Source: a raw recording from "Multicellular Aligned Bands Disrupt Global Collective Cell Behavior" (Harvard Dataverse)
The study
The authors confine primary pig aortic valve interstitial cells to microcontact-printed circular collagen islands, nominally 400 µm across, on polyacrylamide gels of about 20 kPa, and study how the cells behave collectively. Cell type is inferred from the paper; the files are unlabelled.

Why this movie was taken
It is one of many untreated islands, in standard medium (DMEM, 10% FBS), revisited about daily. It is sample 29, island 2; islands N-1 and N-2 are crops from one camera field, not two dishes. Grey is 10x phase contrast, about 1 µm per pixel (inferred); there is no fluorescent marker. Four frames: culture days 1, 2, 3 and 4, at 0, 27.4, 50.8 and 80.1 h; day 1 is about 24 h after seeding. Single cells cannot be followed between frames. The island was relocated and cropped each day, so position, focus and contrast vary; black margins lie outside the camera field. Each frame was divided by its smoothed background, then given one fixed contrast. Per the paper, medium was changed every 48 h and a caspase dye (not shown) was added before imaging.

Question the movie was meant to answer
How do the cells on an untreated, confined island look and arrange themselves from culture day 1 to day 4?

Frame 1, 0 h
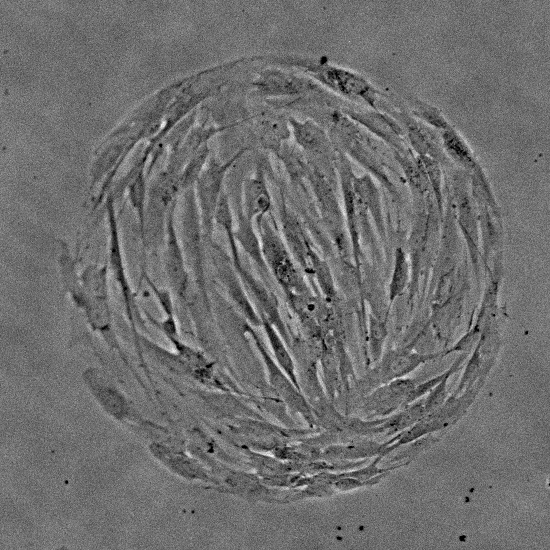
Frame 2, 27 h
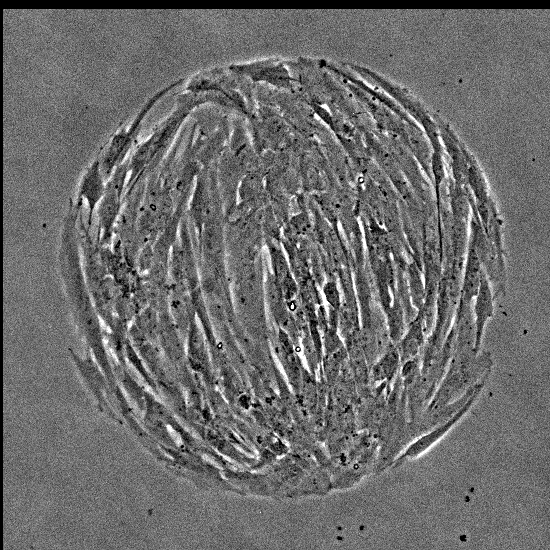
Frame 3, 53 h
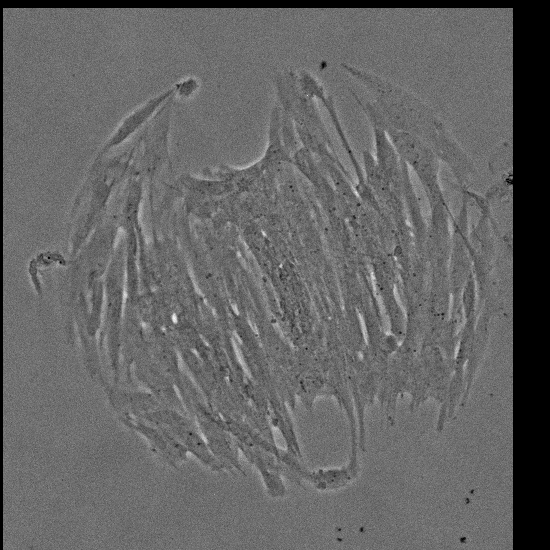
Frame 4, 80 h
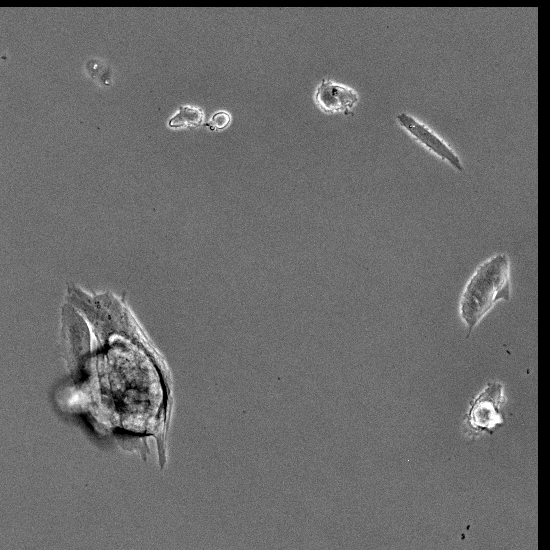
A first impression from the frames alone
Orientational defects move outward before the sheet lets go at those same poles. Seen: on day 1 the axial spindles clash with border-parallel cells near both ends of the band. By day 2 the spindles run almost to the lower rim, so the lower mismatch sits much closer to the border (0.65 to 0.85 of the radius by earlier measurement). On day 3 the large breaches are at these poles. Established: a passive nematic with tangential anchoring on a disc is expected to place two half-integer defects about two thirds of the way out, which fits day 1 but not day 2. Inference: the cells may have lost tangential anchoring at the poles, or built up active axial stress, before detaching. End-on spindles then replace border-parallel cells exactly where failure starts. Outward defect drift could be an early warning of detachment, but one island with two poles is thin evidence, and the upper shift is less certain.

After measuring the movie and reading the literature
Defect drift does not foretell cell-sheet tearing
On three of four round islands of heart-valve cells, the sheet opened near both ends of its band of aligned cells, but only three of those six ends had shown a clear outward move of the alignment mismatch the day before, so the move is not needed and was not shown to be a warning.

Not testable here: what pulls or breaks the sheet, and what happens between daily visits. There is no traction, perturbation or hourly imaging. Also unresolved is whether a dish-wide direction sets the gaps: the three opening islands all have near-vertical bands, and swapping their axes barely lowers the match (76% against 81%).

Pig valve cells first wrap the rim of a round island, then one band of parallel spindles crosses the middle. Two half-integer orientation defects sit where band meets rim layer. The first reader proposed that they move outward before the sheet fails at those poles.

Seen in the main movie: the lower defect moves from 0.61 to 0.84 of the radius (paired +0.22). The upper does not move outward (-0.02). Day-3 gaps lie at 102 and 302 degrees against band poles at 102 and 282, with smaller gaps elsewhere. So the gap location holds, and the drift holds at one pole of two.

Seen in the other islands: 25-1 drifts at both poles and opens at both. Island 16 opens at both without clear drift (+0.04, -0.06). Island 17-1 cannot be tracked from day 1 and opens only slightly, on its flank. In all, three of four islands open near both band poles, and three of six opening poles had drifted. Drift does not correlate with gap size (Spearman -0.26, p=0.62), though six related poles are a weak test. Defect angles do locate gaps, about as well as the band axis.

A steadier feature is the rim. By day 3 tangential order is 0.20 or below at seven of eight poles, counted only where sheet remains; the eighth, 25-1 upper, stays at 0.43. Flanks hold 0.55-0.97. Day-2 frames degraded to day-3 contrast keep their day-2 values, so focus and contrast do not explain it. Cropping is daily and no projection is stated in the record. Three poles lost order while covered, but only one of these opened later, so this is not an established warning either.

Best explanation, inferred: the band takes over the rim at its ends and contraction retracts or detaches the sheet there. Defect position describes that geometry.

Literature. The source paper could not be opened; its record title concerns aligned bands, and I recall, unverified, that it reports detachment at band endpoints. The nearest paper opened, PMC8478414, reports a contractility-dependent circumferential-to-radial switch round the whole rim. What remains possibly new is its confinement to band poles. The drift-as-warning claim is not supported.

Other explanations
1. Outward defect drift warns of detachment. For: 3 of 6 opening poles drifted (29-2 lower, both 25-1). Day-1 defect angles lie on average 7 deg from gap lobes, day-2 defects 12, day-2 axis 8.5 (arithmetic; six poles, differences not tested), so defect ANGLE carries location, at least as well as the axis. Against: 3 of 6 opened without clear drift; drift versus gap Spearman -0.26, p=0.62, six non-independent poles, all of which open, so weak. 0.07.
2. Gaps themselves create the radial rim order. For: island 16 changes both in the same interval (pole order 0.57/0.93 on day 2). Against: persists on covered eroded sheet at 7 of 8 poles; 17-1 falls without pole gaps; 29-2 lower is 0.18 while still covered on day 2. 0.15 as the whole story.
3. Local loss or death of tangential rim cells. For: rim strands end abruptly on day 3. Against: death dye not shown, cause unseen. 0.25, compatible with pulling.
4. Dish-wide direction, printing or handling. For: three axes are near vertical and axis swaps barely lower the match. Against: the lower pole of 16 was largely covered again on day 4, so its print was adhesive; 17-1 has a different axis but no pole gap, so cannot decide. 0.15.
5. Focus, contrast or excerpting. Against: mismatched blur and noise do not remove the three shifts; degraded day-2 frames keep day-2 rim order. 0.04. No projection or averaging is stated in the record; daily crops could miss reversals between visits.

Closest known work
Nearest opened: PMC8478414 (Xie 2021; passages): rat embryonic fibroblasts on 344 um discs go from circumferential at 24 h to radial at the rim at 48 h, needing contractility and cell-cell adhesion; on soft posts they condense inward. Same: tangential rim order lost, contractile retraction. Differs: all round the rim, compact cells, no band and no defect-to-gap link in passages read. Left as possibly new: the switch confined to two band poles, beside gaps.
PMC8767198 (opened, passages): reviews two +1/2 defects at 0.669 R in spindle-cell discs (Duclos 2017, not opened). Same day 1-2 layout; no detachment, fixed tangential edge.
PMC13469578 (opened, passages): model where separating +1/2 defects raise strain and nucleate holes. Same sequence in outline; epithelial, internal holes, spiral flows.
PMC7614076 (Sonam 2023): tried, not readable. PMC10334361 (source): tried, not readable.

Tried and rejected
- My first gap centroids were searched within 35 deg of the axis and so were biased to it; replaced with axis-free lobes.
- My first day-3 rim order included gap pixels; repeated on covered, eroded sheet. This raised 25-1 upper from 0.02 to 0.43, so 'all poles lose order' was dropped.
- Axis-swap test: 0.17 of permutations do as well for three islands (only 6 permutations), 0.04 for four (24), the latter helped by 17-1 having a different axis and few gaps.
- Day-3 defect winding was not used near gaps: spurious pairs.
- 17-1 day-1 defects are disordered (core S=0.11), so no shift is given. By eye, a rim-parallel strand lies near its lower pole on day 4.
- First mask closed over gaps; replaced. Low cover at 225-235 deg in 25-1 on day 2 is a flat side.
- Island 29-1 could not be opened.

